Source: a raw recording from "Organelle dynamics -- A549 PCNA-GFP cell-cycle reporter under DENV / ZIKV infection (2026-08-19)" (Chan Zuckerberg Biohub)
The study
Live A549 human lung adenocarcinoma cells, endogenously tagged with PCNA-GFP and seeded at 70,000 per well, were left uninfected (well B2) or infected with dengue (B3) or Zika virus (B4) at MOI 5. They were imaged in 3D on the mantis label-free and light-sheet microscope, 25 fields per condition.

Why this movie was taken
It is one dengue field (MOI 5) from a systematic collection that allows cell-cycle behaviour to be compared across conditions; it was not chosen for what it shows. Left panel: PCNA-GFP in white, a reporter of S-phase DNA replication foci. Right panel: label-free phase of the same field, one plane. No channel reports which cells are infected. There are 67 frames, 30 min apart, from 5 h to 38 h after infection, at 0.227 µm per pixel; infection precedes the first frame. Fluorescence is a projection that may not span the cells' whole depth, reduced in size and shown with gamma 0.55 at fixed contrast; the brightest parts can saturate. Bleaching, drift and focus are uncorrected. Fields of one well can overlap, so they are not independent replicates.

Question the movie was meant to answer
How do PCNA signal and pattern, cell division, cell shape and cell survival behave over time in a culture exposed to dengue virus, and does anything change?

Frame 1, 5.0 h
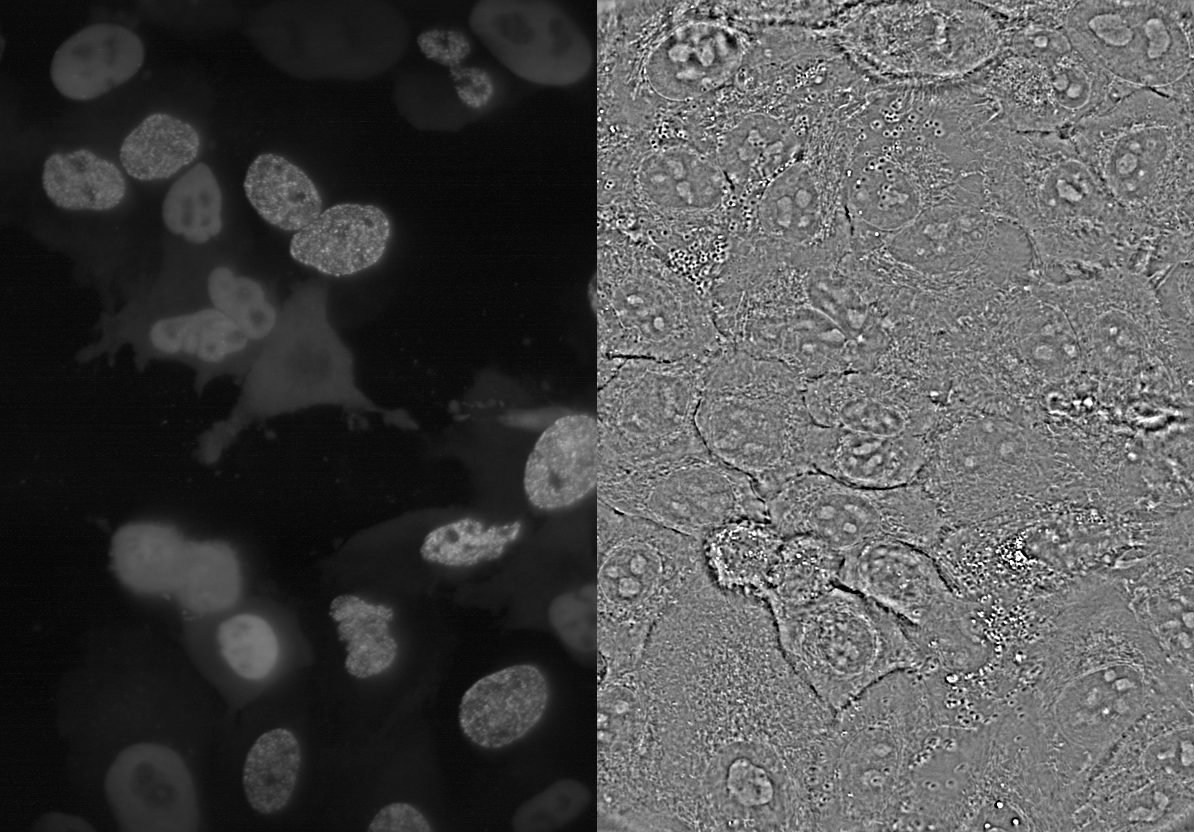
These are A549 lung epithelial cells in a nearly confluent monolayer, with PCNA-GFP made from its own gene locus. PCNA is the sliding clamp that rings DNA and tethers polymerases. In S phase it gathers at replication sites, as many fine foci early and fewer, larger ones late. In G1 and G2 it is diffuse in the nucleus, so those phases look alike in one frame, and it spreads through the cell when the nuclear envelope breaks down at mitosis. Dengue virus copies its RNA on ER membranes in the cytoplasm, so any effect on the host's cycle would be indirect. Known infections need roughly a day to yield much progeny, making 5 h early, and nothing here marks which cells are infected.

The population is unsynchronised. About ten nuclei carry dense fine foci, consistent with early to mid S phase, while others are smooth with dark nucleoli. Two adjoining rounded cells hold diffuse PCNA and are probably in or just leaving division. A spread, triangular cell has PCNA through its cytoplasm without nuclear enrichment, and phase shows no nucleus or nucleoli inside its outline. It may be an anucleate fragment left by a faulty division, which would give PCNA no nucleus to enter. Several nuclei are lobed or paired, so abnormal shapes already exist. Many nuclei seen by phase have little PCNA signal, implying low or absent reporter expression. Most cells remain spread and attached.

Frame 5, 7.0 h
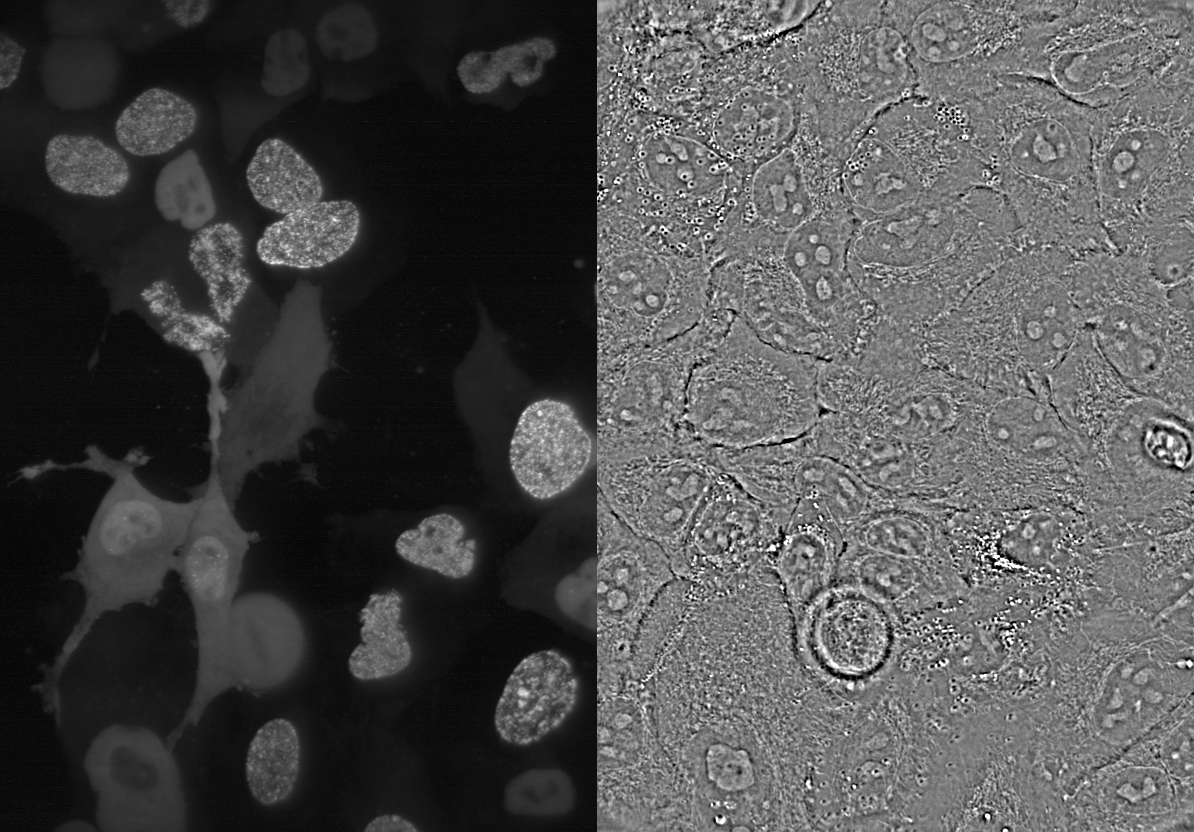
The cell cycle is advancing through several transitions at once. The paired lobed nuclei enter S phase together: their PCNA is smooth at 5 h, shows a few points by 5.5 h and is packed into bright foci by 6 h, as clamps load onto replicating DNA. Such close timing suggests a shared cytoplasm or sister cells.

The two rounded cells were evidently just leaving division. They flatten, send out long protrusions and partly re-concentrate PCNA in small nuclei, as expected for new G1 daughters. The smooth, bright nucleus beside them was probably in G2, because by 7 h that cell has rounded up and its PCNA has spread through it, marking mitotic entry. A cell near the top edge did the same by 6.5 h.

Elsewhere, foci in one S-phase nucleus coarsen, consistent with mid-S progression. The PCNA-diffuse triangular cell stays attached and motile, still without nuclear enrichment. These transitions give no sign of a general cycle block this early.

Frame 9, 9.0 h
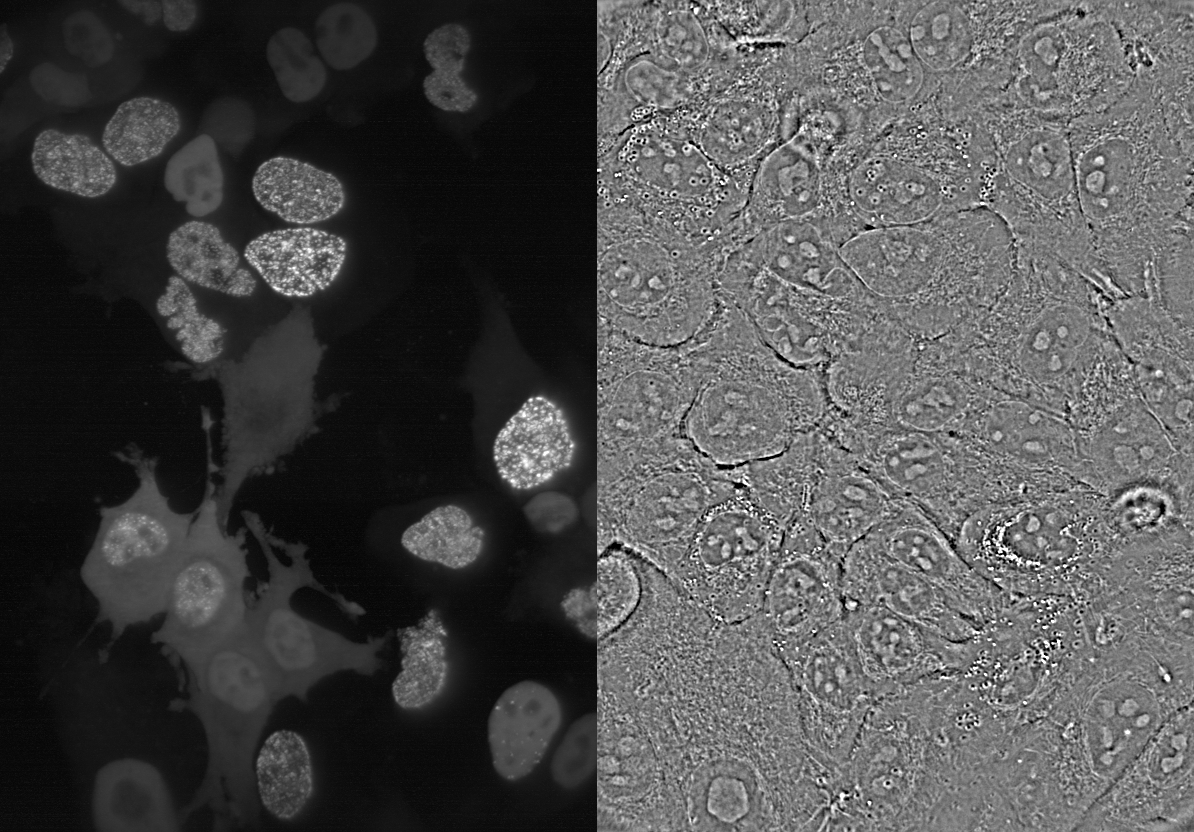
Individual cells complete both ends of the cycle in this interval. The cell that rounded up by 7 h splits into two daughters by 7.5 h. Their nuclei re-form and visibly hold PCNA by 8–8.5 h, while the cells flatten and extend branched protrusions, so mitotic exit and respreading take about an hour. The mitotic cell near the top edge has probably divided too, leaving two small, dim nuclei.

One S-phase nucleus at lower right gathers its PCNA into progressively larger clusters until 8.5 h, then turns almost smooth with a few residual spots by 9 h. This fits clamp unloading as late replication finishes and the cell enters G2. A smooth nucleus at the right edge fills with foci by 7.5 h, marking S-phase entry, and others coarsen.

The older daughters gain patchy nuclear PCNA, perhaps preparing for S phase, though definite replication foci are not clear. The triangular cell still lacks nuclear enrichment. Replication and division therefore still proceed, without showing whether these cells are infected.

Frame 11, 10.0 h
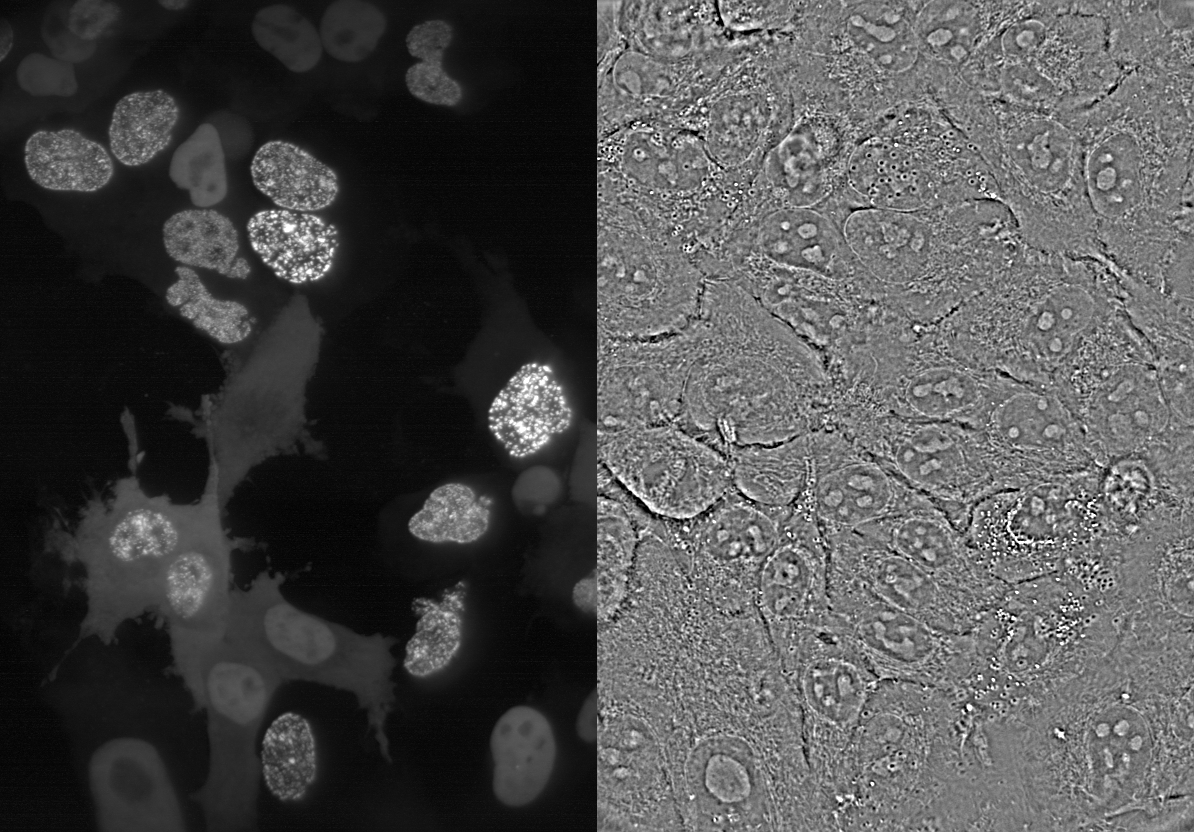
The daughters already rounded at 5 h now appear to be replicating DNA: their patchy nuclear PCNA sharpens into distinct foci by 10 h, so G1 probably lasted only about five hours, though their birth was not seen. PCNA also remains in their cytoplasm. Their younger neighbours, born near 7.5 h, are still in G1, with enlarging nuclei and smooth PCNA excluded from nucleoli.

The lower-right nucleus loses its last spots, supporting the earlier reading that it finished S phase and entered G2. Other nuclei are mid-course: the bright one at the right and one of the upper pair gather PCNA into larger, brighter clusters, as replication shifts to later-replicating domains. Irregular, lobed nuclei retain dense foci, so their shape does not prevent replication.

Next to the bright right-hand nucleus, a small, smooth PCNA body becomes rounder and gains a bud, matching a compact, refractile cell in phase. It may be dying, but one such cell cannot be attributed to dengue.

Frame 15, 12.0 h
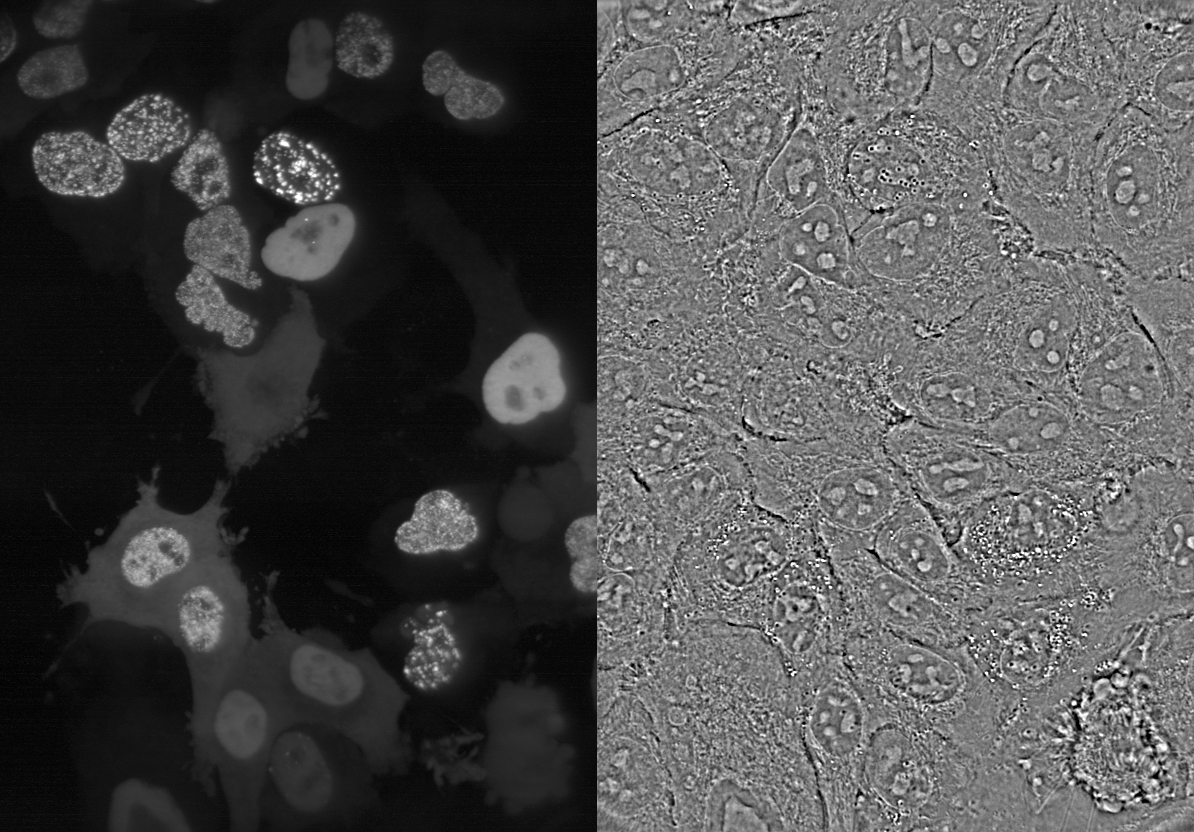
S phase is ending in several cells while others begin it. The two brightest nuclei concentrate PCNA into fewer, larger late-replication clusters by 11 h. By 11.5 h they are almost uniformly filled, with only a few residual spots, and by 12 h they are nearly spot-free. Their clamps are probably unloaded as the last domains finish, returning PCNA to the nucleoplasm as these cells enter G2. A dimmer nucleus near the younger daughters follows by 12 h. Meanwhile, two previously smooth nuclei gain foci by 11.5–12 h, marking S-phase entry.

The lower-right G2 cell loses its nuclear PCNA boundary and visible nucleoli by 11.5 h, then contracts by 12 h, leaving a ragged margin. This fits mitotic entry after a G2 of about 2.5 h, but with no chromosome marker death is not excluded.

The suspected dying cell loses refractility as its PCNA body dims and enlarges, so its fate is uncertain. The observed transitions still argue against a general cycle block.

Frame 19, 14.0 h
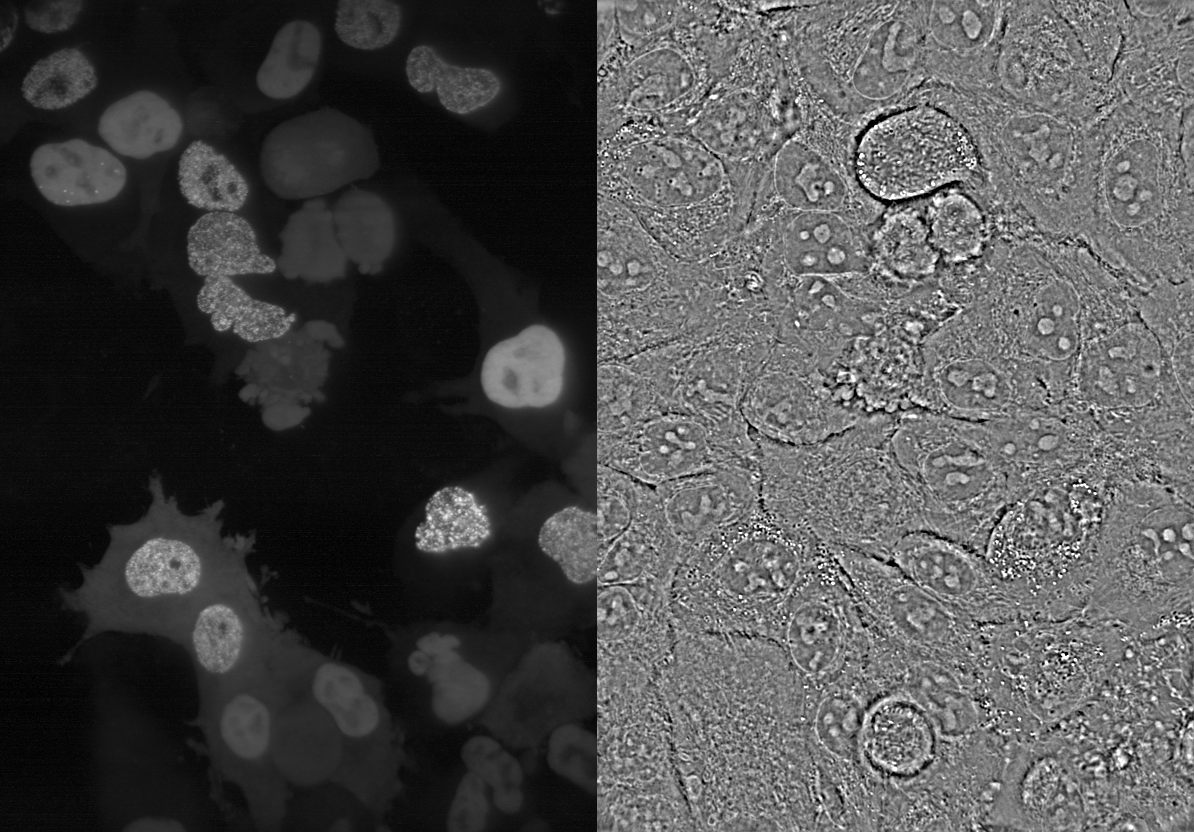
Cells that finished replicating are now moving on into mitosis. The smooth G2 nucleus above the lobed pair loses its envelope by 13.5 h as its cell rounds up, and two daughters stand there by 14 h. Its upper neighbour still held large late foci at 12 h, is smooth by 12.5 h and has rounded by 14 h, so its G2 lasted only about 1–1.5 h. A cell among the younger daughters also rounds by 13 h but has not divided by 14 h. Meanwhile the upper-left pair leaves S phase about half an hour to an hour apart, each passing through sparse, bright clusters before PCNA becomes diffuse.

The contracted lower-right cell was dividing rather than dying, because two nuclei re-form by 12.5 h. They lie side by side, while a separate part of the cell respreads full of PCNA and shows no nucleus in either channel. Both chromosome sets probably stayed together, leaving an anucleate fragment.

The triangular cell, which likewise shows no nucleus in phase, shortens, then by 14 h contracts into rounded blebs. With no visible nucleus to divide it is probably dying; dengue cannot be assigned as the cause.

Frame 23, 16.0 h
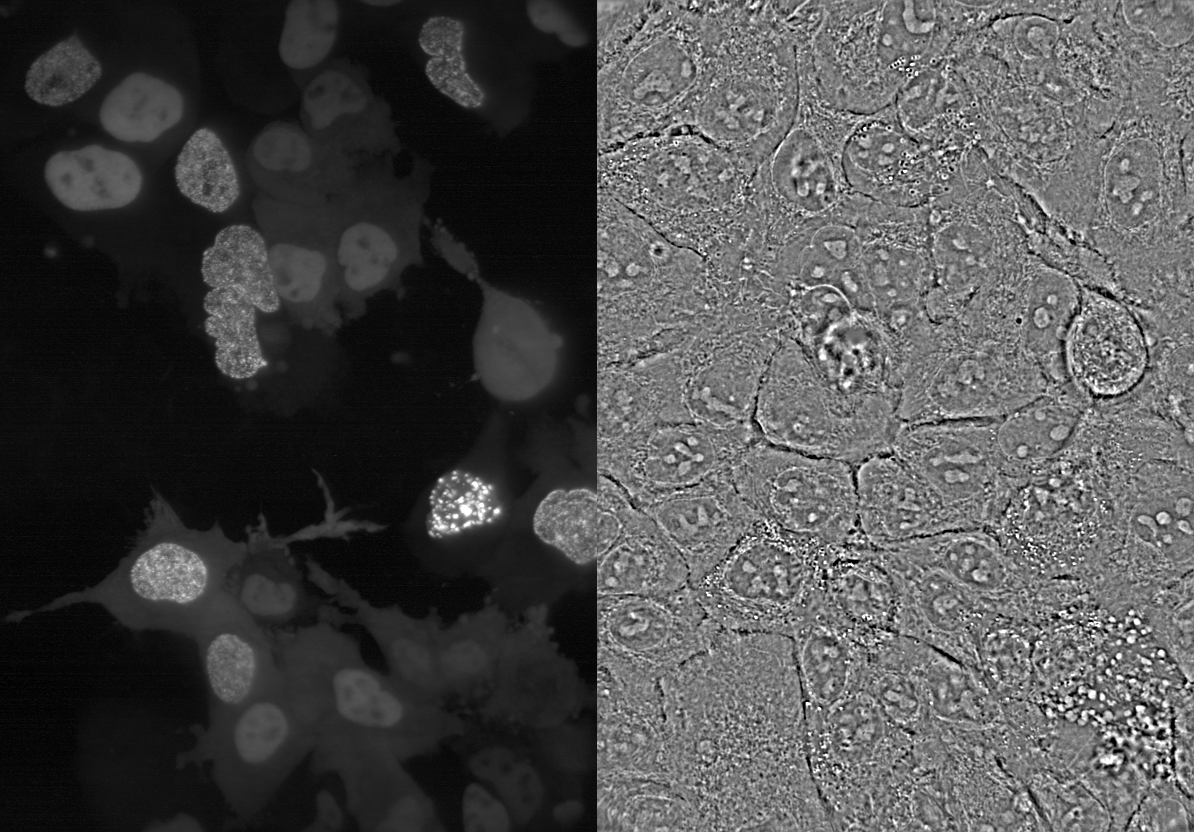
Division continues, and a cell death now becomes convincing. The triangular cell, already blebbing and apparently anucleate, shrinks into a granular mass while its PCNA fades steadily and is almost gone by 16 h. This fits death with leakage or breakdown of protein. A second death is probable at lower right: a cell with a smooth PCNA-filled nucleus at 14.5 h has shrunk by 15 h, and by 15.5 h its nucleus is gone and refractile vesicles stand in its place, spreading over the neighbouring anucleate fragment. Nothing ties either death to dengue.

Mitosis remains efficient elsewhere. The large rounded cell above divides by 14.5 h, and its daughters re-form nuclei while spreading beside the earlier pair. The cell rounded among the younger daughters blebs at 14.5 h and respreads, so it probably divides, and a low-reporter cell with an aligned plate at 14.5 h has two nuclei by about 16 h. A lower-right cell with a lobed nucleus rounds by 15 h and has two daughters by 15.5 h, so a misshapen nucleus does not prevent division. The bright right-hand nucleus, smooth since about 12 h, loses its boundary as its cell rounds at 16 h, giving a G2 of about 4 h, far longer than its neighbour's. Below it, PCNA gathers into fewer, larger clusters, marking progression into late S phase.

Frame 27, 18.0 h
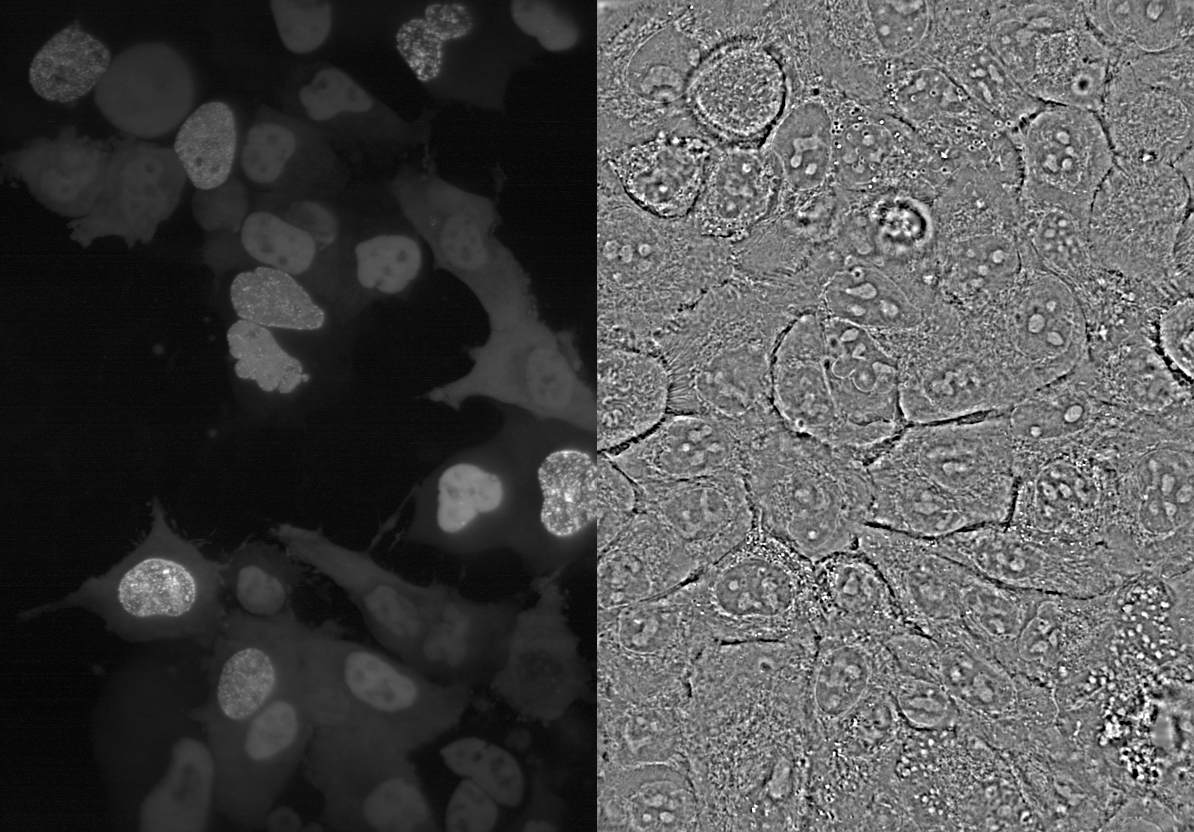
Mitosis and S-phase exit continue in parallel, so both labelled and low-reporter cells still cycle at 18 h. The rounded cell beside the large S-phase nuclei elongates with blebbing poles by 16.5 h, as in anaphase. Its daughters separate by 17 h and re-import PCNA into small nuclei by 17.5–18 h. The upper-left pair, which left S phase close together, now diverges: one rounds by 16.5 h and divides by 17 h, while the other rounds only at 18 h. A low-reporter cell at the right edge shows an aligned metaphase plate in phase at 17.5 h.

Late replication ends abruptly in the brightest nucleus, whose clusters mostly vanish within 30 min, presumably by clamp unloading. The lobed pair, replicating since about 6 h, loses much of its foci together at 18 h. This suggests a roughly 12-h S phase nearing completion and supports a shared cytoplasm or sister timing.

Refractile remnants condense centrally and the lower-right vesicle patch persists, still without a link to dengue. The PCNA-filled fragment there has gained no nucleus some 5 h after the division that made it, supporting an anucleate origin.

